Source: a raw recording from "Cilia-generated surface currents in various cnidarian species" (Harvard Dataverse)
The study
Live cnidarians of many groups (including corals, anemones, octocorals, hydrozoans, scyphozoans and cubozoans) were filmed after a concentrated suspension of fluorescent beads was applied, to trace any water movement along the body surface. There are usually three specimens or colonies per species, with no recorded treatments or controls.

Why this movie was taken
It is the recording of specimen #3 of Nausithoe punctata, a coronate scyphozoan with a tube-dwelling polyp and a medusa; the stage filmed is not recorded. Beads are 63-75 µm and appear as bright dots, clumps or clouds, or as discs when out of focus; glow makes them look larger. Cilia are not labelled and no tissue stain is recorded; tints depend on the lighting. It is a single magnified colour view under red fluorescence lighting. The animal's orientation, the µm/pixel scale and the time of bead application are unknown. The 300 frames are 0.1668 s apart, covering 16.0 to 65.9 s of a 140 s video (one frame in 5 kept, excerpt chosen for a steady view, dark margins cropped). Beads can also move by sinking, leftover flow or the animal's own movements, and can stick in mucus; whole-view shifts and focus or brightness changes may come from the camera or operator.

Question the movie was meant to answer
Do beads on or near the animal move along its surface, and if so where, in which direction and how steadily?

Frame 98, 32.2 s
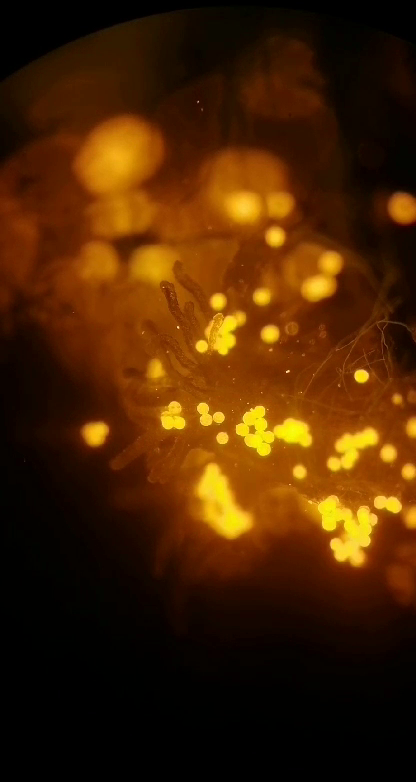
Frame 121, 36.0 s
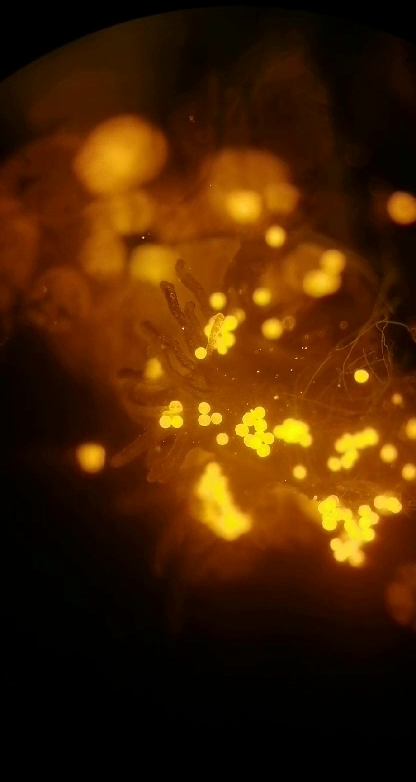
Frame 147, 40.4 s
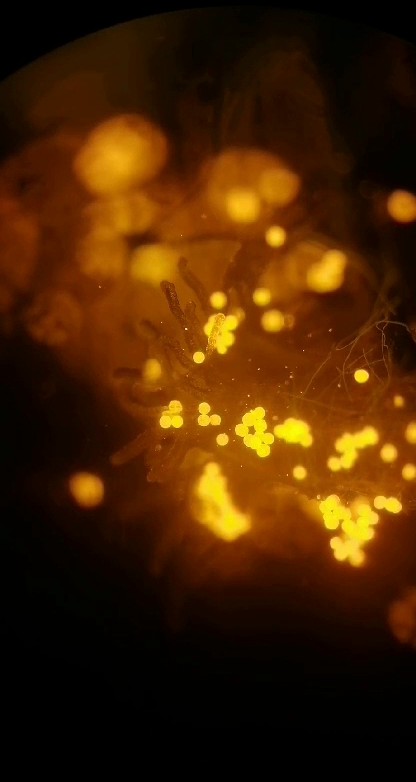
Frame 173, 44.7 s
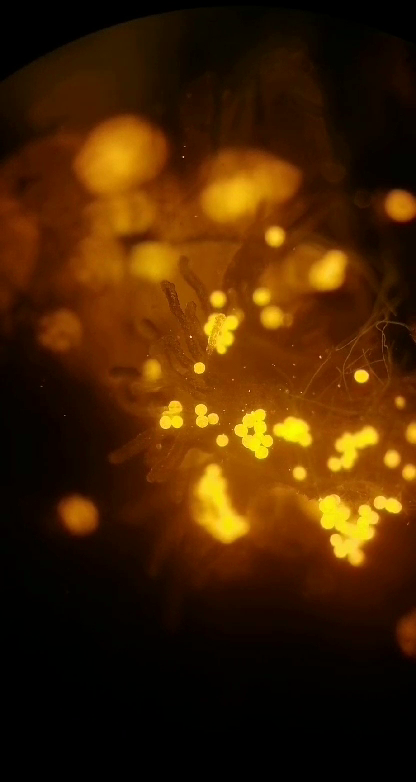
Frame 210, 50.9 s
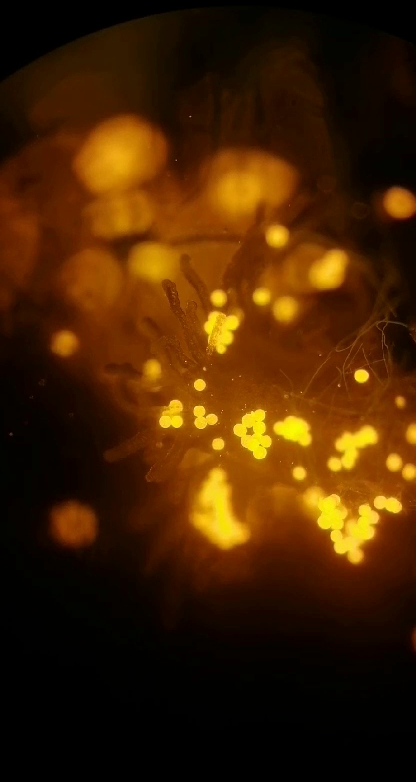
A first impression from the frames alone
Beads leave the focal plane one after another along the upper crown, against the speck stream. Seen: one bead of the upper pair blurs and moves toward the blurred mass from about 31 to 44 s. The bead left behind begins the same blurring from about 53 s. A third bead, beside the bead-laden tentacle, shifts by roughly three bead diameters over the movie, against the drift, and fades into blur. The nearby beads on the tentacle stay sharp, so a focus change of the whole view does not explain it. Nearby specks move the opposite way, toward the row. The notes treated these as separate small shifts, but together they look like staggered departures on one side of the crown. Inference: a mucus sheet or strand lifting off, a return limb of circulating water, or a tentacle rising beneath them could do this. A dark process becomes clearer in this area from about 40 s, which favours the last option. Staggered loss of particles from a surface is what cleaning would look like, but contact with tissue is not visible.

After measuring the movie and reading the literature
Beads slip behind a jellyfish polyp's tentacles
In a movie of what looks like a tube-jellyfish polyp, three tracer beads go out of focus one after another at the crown, two of them drifting against the fine particles nearby; an opposite-moving bead also occurs in a second animal, and settling or a weak return flow behind the tentacles could explain it.

What cannot be tested here comes first: there is no depth calibration, no cilia-arrested or dead animal and no bead-only dish, so the cause is open. An attempted automatic census of every bead also failed. The counts below are hand-picked.

The animal looks like a Nausithoe polyp seen at its crown (inference; the stage is not recorded). Fine specks stream down and left toward a row of beads. Three of three named beads go out of focus at different times, but only two of three drift against that stream. The single bead, C, moves up from the first frame at about 1.2 px/s, against specks passing at 7-8 px/s. The upper pair bead, A, starts to fade at about 28-29 s and also moves up. The lower bead, B, holds still until about 49 s, then widens; tissue with sharp edges then cuts across its disc. Nearby control beads stay sharp, so whole-view focus or drift is excluded.

The second check changed one verdict. Specimen 2, first called untestable, holds a similar case: a soft bead moves up at about 4.5 px/s and blurs, crossed by an in-focus tentacle tip, while 37 of 39 nearby speck tracks move down. In specimen 1 a still bead pair blurs and is crossed by tissue, without long drift. Adding a left-hand clump in the main movie gives six departures in three movies. Nearer tissue crosses the disc in four of six; three of six drift against the specks while blurring. A tentacle rising beneath the beads is therefore not supported.

The source paper says beads were released above the animals, sank slowly and adhered. Beads coming loose or settling behind the crown at different times is the simplest account (about 50%). It does not explain the sideways drift. A weak return flow behind the crown is a close rival (about 35%), helped by the left clump's reversal. Against it, B and the specimen 1 pair hardly drift, another left-hand bead blurs while still going with the stream, and a particle beside C sharpens while moving up. A thread or hidden tissue remains possible (about 15%). Cleaning is not shown.

A single two-dimensional view stacks layers, so 'against the stream' may mean two depths rather than one surface. The excerpt also misses C's start.

The nearest paper is the source itself, which reports foot-to-tentacle currents in Nausithoe polyps but, in the passages read, neither these departures nor depth structure. Ciliary vortices near polyps are known in corals. What is new is small: a described case, with a lead on layered flow.

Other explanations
1) Opposite, deeper return flow as the main cause, about 35%. For: 3 of 6 departures go against the specks, in 2 of 3 movies; masses leave the same way; the left clump goes down with the stream (y about 414 to 525, f61-200), then its lower disc edge rises 546 to 517 over f200-300. Against: B and the specimen 1 pair barely drift; the late left bead blurs while still going with the stream; a particle beside C sharpens while moving up; depth sign of A and C is unmeasured; leftover flow from application is not excluded.
2) Hidden tentacle or mucus thread carrying beads, about 15%. For: B's long hold, C's smooth slow path. Against: no strand seen. The visible dark process darkens from about f90-165, after C and A had begun to change and about 120 px from C. Tissue lies in front of B, so a tentacle 'rising beneath' is not supported; it may help hide B.
3) Whole-view focus, stage drift or exposure: rejected by controls.
4) Stereomicroscope parallax: unlikely as sole cause; B widens about 3.5 px while shifting about 5 px, C about 5 px while shifting about 37 px. Not calibrated.
5) Active cleaning: no evidence of contact or directed removal.

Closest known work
Nearest: PMC13111671 (passages opened). Same dataset, same genus; polyp currents from foot to tentacles and mouth, beads settle and adhere. Left as new: only the described departures behind the crown and the opposite drift of 3 of 6 hand-picked objects; no depth or release analysis was found in it.
PMC13319206 (passages opened): black corals; ciliary flow up to the mouth, then out to the tentacles, with vortices. Same kind of recirculating near-polyp flow, in another group, with PIV of the flow field.
PMC7200650 (passages opened): Porites ciliary vortices 200-500 um across with water moving toward and away from tissue; different animal and scale.
PMC9473484 (abstract only): sponges moving particle-laden mucus against inflow; mucus seen there, not here.

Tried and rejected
Whole-view defocus, drift, exposure step; repeated frames: none identical; parallax alone; dark process as trigger for C or A. 
Failed measurements: free tracker wandered, replaced by constrained fits (A unused after f160, C after f241). Two blob tracks jumped: left clump redone in a check and used from f61, specimen 1 used only to f181 then by eye. The automatic bead census first crashed, then returned 21 of 23 'changed' in the main movie and 6 of 11 in specimen 1, with evident jumps onto neighbours; discarded, so no rate is claimed. Specimen 2 control fits drifted from bad seeds before settling; only the stable y near 300 of one bead (f121-300) is usable.
Could data handling produce it? One frame in 5 and a steady excerpt cannot create opposite drift, but C was already moving at the start, so its true onset is unseen. One 2-D view stacks depths: 'against the stream' may compare different layers. My 3-frame averages and running-median speck filter do not alter the direct views.

